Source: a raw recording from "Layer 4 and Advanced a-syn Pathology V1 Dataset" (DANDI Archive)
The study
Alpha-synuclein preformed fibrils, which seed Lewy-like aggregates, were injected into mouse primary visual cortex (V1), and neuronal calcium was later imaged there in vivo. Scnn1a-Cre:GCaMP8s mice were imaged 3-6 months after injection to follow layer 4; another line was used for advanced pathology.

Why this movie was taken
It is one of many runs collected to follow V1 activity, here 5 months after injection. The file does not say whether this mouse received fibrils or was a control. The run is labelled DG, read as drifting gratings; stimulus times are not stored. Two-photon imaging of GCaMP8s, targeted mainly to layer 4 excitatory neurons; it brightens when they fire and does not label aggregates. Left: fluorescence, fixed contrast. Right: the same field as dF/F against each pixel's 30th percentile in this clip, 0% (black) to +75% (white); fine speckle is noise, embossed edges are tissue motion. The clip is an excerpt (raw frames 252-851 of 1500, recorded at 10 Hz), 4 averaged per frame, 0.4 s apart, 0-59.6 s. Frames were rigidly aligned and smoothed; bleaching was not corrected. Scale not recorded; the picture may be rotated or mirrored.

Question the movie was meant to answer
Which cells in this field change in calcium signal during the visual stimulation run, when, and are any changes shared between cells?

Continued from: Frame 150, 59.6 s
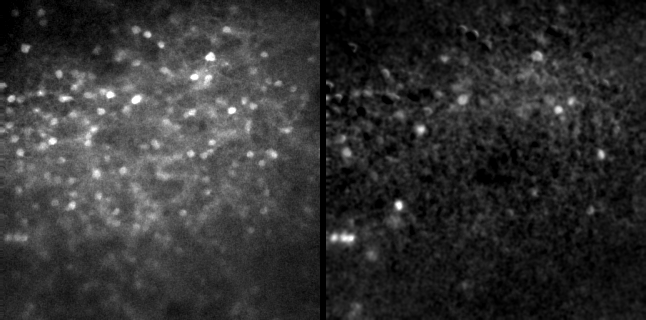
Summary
In V1, thalamic and local cortical input drives layer 4 neurons; their spikes admit calcium, which GCaMP8s reports. Here activity was sparse, and the active set changed every few seconds. An isolated cell at the band's sparse margin and an upper central pair led at 0–1 s; the margin cell fired again from 3.6 s until about 8 s. A large upper-middle neuron and two end-of-band neurons surged at 7.2–8.4 s, and an upper-flank group with nearby neuropil followed around 10.4 s. After a lull near 13–18 s, neurons below the band joined one by one (20–24 s), then two in the dim zone and one of a second upper pair (24–27 s). Few cells fired from 30 to 42 s, apart from an upper-edge neuron with three bursts and the large neuron, active again at 38.4–39.2 s. A field-edge neuron stayed bright from about 41 to 51 s, one below the band from 46 to about 56 s, and others took over to 59.6 s. Most signals faded over one to several seconds, consistent with slowing firing and calcium clearance.

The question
Partly answered. Dozens of scattered somata change, each on its own time course. The clearest are the large upper-middle neuron and end-of-band pair (8.4 s), one cell of the second upper pair and the dim-zone cells (25.6 s), and the cell below the band (59.6 s), which was also active at 22–28 s. Some changes are shared: neuropil and nearby cells rise together around 10.4 and 38.8 s, several scattered cells peak at 33.6–34.4 s, and the number of active somata rises and falls more than independent cells would. The field-wide falls at 13.2, 36.8 and 52.0 s are less informative, because somata and haze dim together. Neighbours start and stop separately, so no single common burst explains the somata. Without stimulus times, none can be assigned to gratings. In other work about 90% of mouse layer 4 neurons responded to gratings (PMC7092962), so sparse firing in one minute does not define the responsive set. Pathology cannot be inferred.

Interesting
1. Field-wide troughs recur while a few neurons stay active. The field loses 11–19% of its light, yet the ratio of soma to surrounding haze changes by only 1–3%. Loss of neuropil input alone should raise that ratio, so a common brightness or focus change is the likelier main cause. Blood absorption can dim two-photon signals, including at grating onset, but average effects on GFP at locomotion onset were near 1% (PMC12119086), so it may not suffice. Similar fluctuations occur in other runs of this dataset. Record laser power, pupil, running and a calcium-insensitive red label.

2. The field-edge neuron stayed bright for about 10 s, through troughs at 44.0 and 46.8 s, then ended. Repeated firing is likely. It is not unique: a cell below the band lasted as long here, and episodes over 7 s occur in two other runs of this mouse and one of another mouse, so abnormal excitability is not needed to explain it. Align such episodes to stimuli and compare known fibril and control mice, with later aggregate staining.

3. The beaded row at the field edge, strongest at 58.8–59.6 s, was active several times before: one element at 7.6 and 19.6 s, a second by 22 s, and the outermost most strongly at 25.2 s. Fixed positions and different histories favour adjacent cells over one process or a tissue jolt. Confidence is moderate. Inspect unaveraged frames, then image it at higher magnification with a z-stack.

